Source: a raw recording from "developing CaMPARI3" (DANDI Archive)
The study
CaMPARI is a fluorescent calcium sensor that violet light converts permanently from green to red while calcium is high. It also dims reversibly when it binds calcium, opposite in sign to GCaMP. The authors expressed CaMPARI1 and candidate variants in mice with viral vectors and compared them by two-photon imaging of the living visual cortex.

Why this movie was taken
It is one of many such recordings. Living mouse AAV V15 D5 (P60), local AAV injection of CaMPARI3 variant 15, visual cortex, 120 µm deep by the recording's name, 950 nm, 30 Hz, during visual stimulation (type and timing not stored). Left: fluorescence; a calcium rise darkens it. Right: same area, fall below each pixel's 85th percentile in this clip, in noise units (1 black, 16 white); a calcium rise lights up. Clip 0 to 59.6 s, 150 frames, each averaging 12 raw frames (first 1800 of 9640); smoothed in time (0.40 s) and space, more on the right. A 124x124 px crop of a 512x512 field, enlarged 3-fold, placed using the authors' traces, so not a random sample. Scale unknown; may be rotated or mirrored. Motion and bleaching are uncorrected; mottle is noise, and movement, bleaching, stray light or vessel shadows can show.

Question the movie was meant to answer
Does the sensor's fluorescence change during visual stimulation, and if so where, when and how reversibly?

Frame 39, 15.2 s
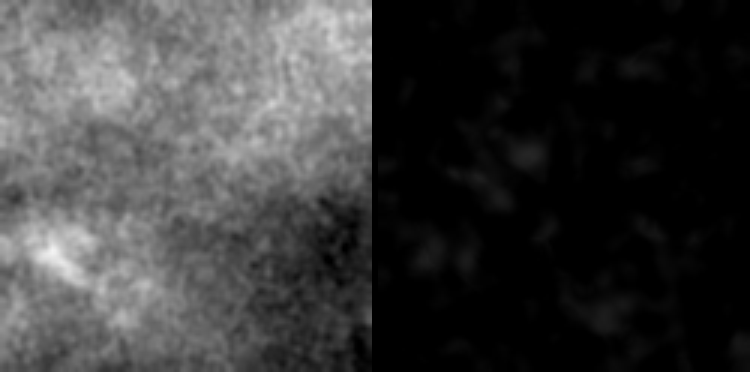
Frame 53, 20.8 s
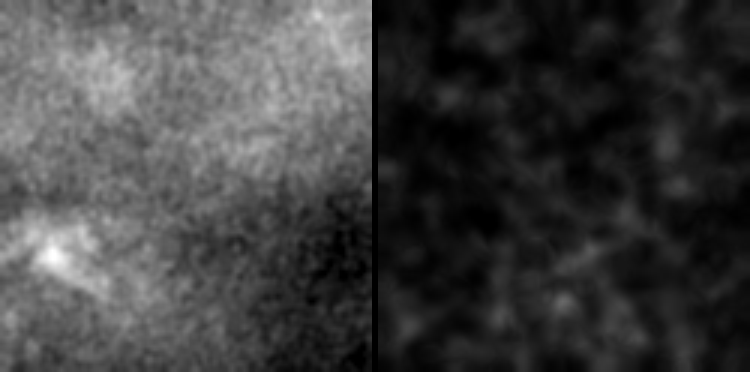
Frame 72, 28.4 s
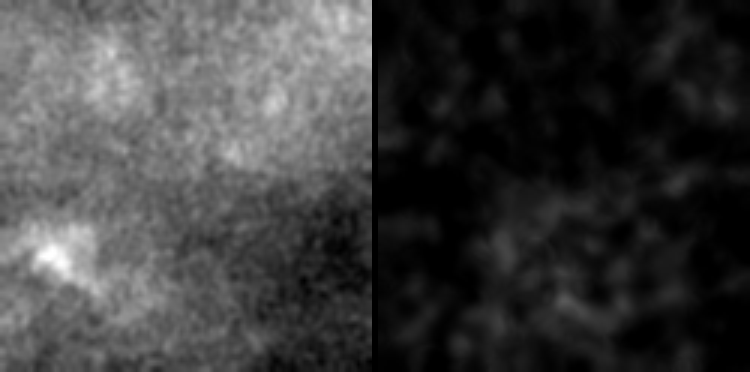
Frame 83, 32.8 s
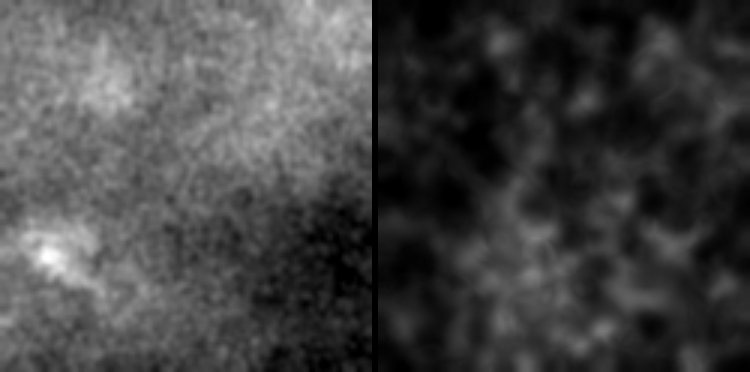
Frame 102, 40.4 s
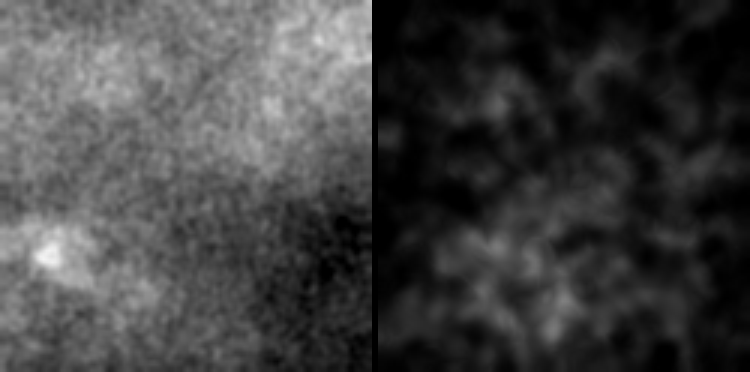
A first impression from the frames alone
Bright patch dims late, about 4 to 5 s after each shared onset, in three of four cycles. Frames and earlier measurements: the patch dims apart from the tissue from about 12 s, when a compact round spot covers it in the fall map at 13.6 s. It does so again from about 48 s, with the strongest spot of the clip at 50.0 to 51.2 s. Note 6 also records a loss of about 4% as the rest recovered, after about 36.8 s. The summary counted only two events; adding this weaker third one puts the starts about 4, 4.8 and 4 s after the shared falls near 8, 32 and 44 s. Cycle 2 shows little. Inference: if stimuli last 4 s, as in the related study, this would be an offset or delayed response that skips some cycles, perhaps because stimulus direction changes. The 48 s event stayed after the patch was followed in place. The third event overlaps a sideways return of the tissue and is weak.

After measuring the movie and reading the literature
One bright spot dims after each stimulus ends
In a mouse's visual cortex, one bright spot, possibly a cell, dimmed by 3 to 8% shortly after three of four presumed ends of a repeating visual stimulus, which suggests a calcium rise, whereas 17 of the 26 most strongly dimming spots across six movies dimmed near the presumed stimulus start.

CaMPARI darkens when calcium rises, so a spot that darkens apart from its surroundings may be a cell becoming active. What would settle this finding could not be tested: stimulus times and directions are not stored, and the rest of the recording is not available here. What follows rests on one spot and four cycles.

The dimming itself is there. Just after 12, 24, 36 and 48 s the raw core of the patch changes by -7.0, 0.0, -3.4 and -8.5%, and the surround by +0.2, +1.6, +1.1 and -2.3%. Three of four cycles show it, with or without registration. Removing motion and focus measures shrinks but keeps it. The first dip reverses fully, the second only slightly in raw units, the third partly.

The timing rests on a clock shared by the movies. Of 16 shared falls detected in six movies, 14 come 7.5 to 9.0 s into each 12 s from recording start. A stimulus tied to the recording is the natural cause (inference). A related study used 4 s gratings and 8 s blanks (PMC6202339), which puts stimulus ends at 12, 24, 36 and 48 s. The patch falls fastest at 12.8, 37.2 and 49.2 s.

That makes an offset response the best single explanation, at about even odds. Three random times would agree this well with p 0.004, but the phase was chosen afterwards, and counting a smaller fall at 9.2 s gives p 0.17. The last event begins with a whole-crop fall at 48.0 s, with some sideways shift and slight focus loss. Spontaneous activity remains the main rival. Direction selectivity as the reason for the skipped cycle is untested.

The spot is unusual among those measured. Of 415 bright spots in six movies, 26 dip by more than 3.5% on the cycle average: 17 near presumed onset, 8 at other phases, all in one poorly timed movie, and only this patch at offset. None of the five other movies has a matching case.

Could processing have made it? Averaging 12 frames and smoothing by 0.4 s blur timing but cannot make multi-second local dips. No motion correction was applied, which mainly concerns the later two events. The crop and excerpt were placed on the clearest local dip, so how common such spots are cannot be judged, and the patch's rank is biased upward.

The nearest known result is late reactivation after brief grating flashes in mouse V1 (PMC4537103). I found none with CaMPARI; a related analysis counts only the 4 s of stimulus (PMC9871923). The new part is small: one candidate case.

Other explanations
1. Spontaneous events near offset by chance, 28%. For: three events; phase picked afterwards; p 0.17 when the 9.2 s fall is counted; extra whole-crop fall at 48 s. Against: p 0.004 for the three alone; they are the deepest dips of the clip.
2. Slow or delayed response to the grating, or a stimulus longer than 4 s, 12%. For: duration is borrowed. Against: surrounding tissue is recovering as the patch falls (rises at 14.0, 25.6, 37.6 s); 17 of 26 strongly dimming spots dim near the presumed onset.
3. Axial or sideways movement, 8%. For: motion and focus terms explain 30% of the trace; upper-field shift changes by -0.99 and -0.84 px across the second and third events; template match falls by 0.022 and contrast by 0.042 at the third. Against: dips remain after regression; the first event has little shift (-0.24 px) and no focus loss.
4. Recovering neuropil entering the subtraction: contributes, mainly to the second event and to cycle 2, but the raw core itself falls 3.4 to 8.5%.
5. Slow bleaching: does not produce the first, fully reversed dip; it may add to the incomplete later recoveries.

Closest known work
- PMC4537103 (opened, passages), nearest: mouse V1 layer 2/3 neurons reactivate hundreds of ms after a 17-50 ms grating flash, for about 2 s. Same: late activity after a grating. Differs: brief flashes, awake mice, Fura-2 and electrophysiology. Left as new: only one candidate spot seen with a CaMPARI3 variant, after a presumed 4 s stimulus.
- PMC9871923 (opened, passages): CaMPARI1/2 dim during 4 s gratings in V1; the response is measured only within the 4 s, so a response after offset would not be scored.
- PMC6202339 (opened, passages): CaMPARI2 in V1, 4 s grating plus 8 s blank; source of the inferred clock.
- PMC11039481 (opened, passages): delayed V1 responses to illusory gratings; different effect.
- PMC5519560 and PMC7237886 (opened; searches for offset terms gave no match).
- PMC9072422 (not opened, abstract): ON/OFF domains in mouse V1.

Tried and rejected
- An 8 s cycle (9640 frames is about 8 directions x 5 repeats x 8 s): rejected. Sine fits at 8 s explain 0-13% of variance, at 12 s 27-78%; in this movie and rec_15977346, 13 s fits slightly better than 12 s. A 12 s cycle gives only about 26.8 cycles per recording, fewer than 40 trials; unexplained.
- Registration artefact: three choices agree.
- Motion and focus: reduce but do not remove the dips.
- Offset spots elsewhere: of 26 spots whose cycle-averaged dip exceeds 3.5%, 17 peak at 7-10 s (onset), 1 at offset (this patch), 8 at other phases. The 8 are all in rec_15977346, mostly with two usable cycles. So the test detects dimming, but it does not find a second offset spot.
- First registration attempt failed on a software argument.

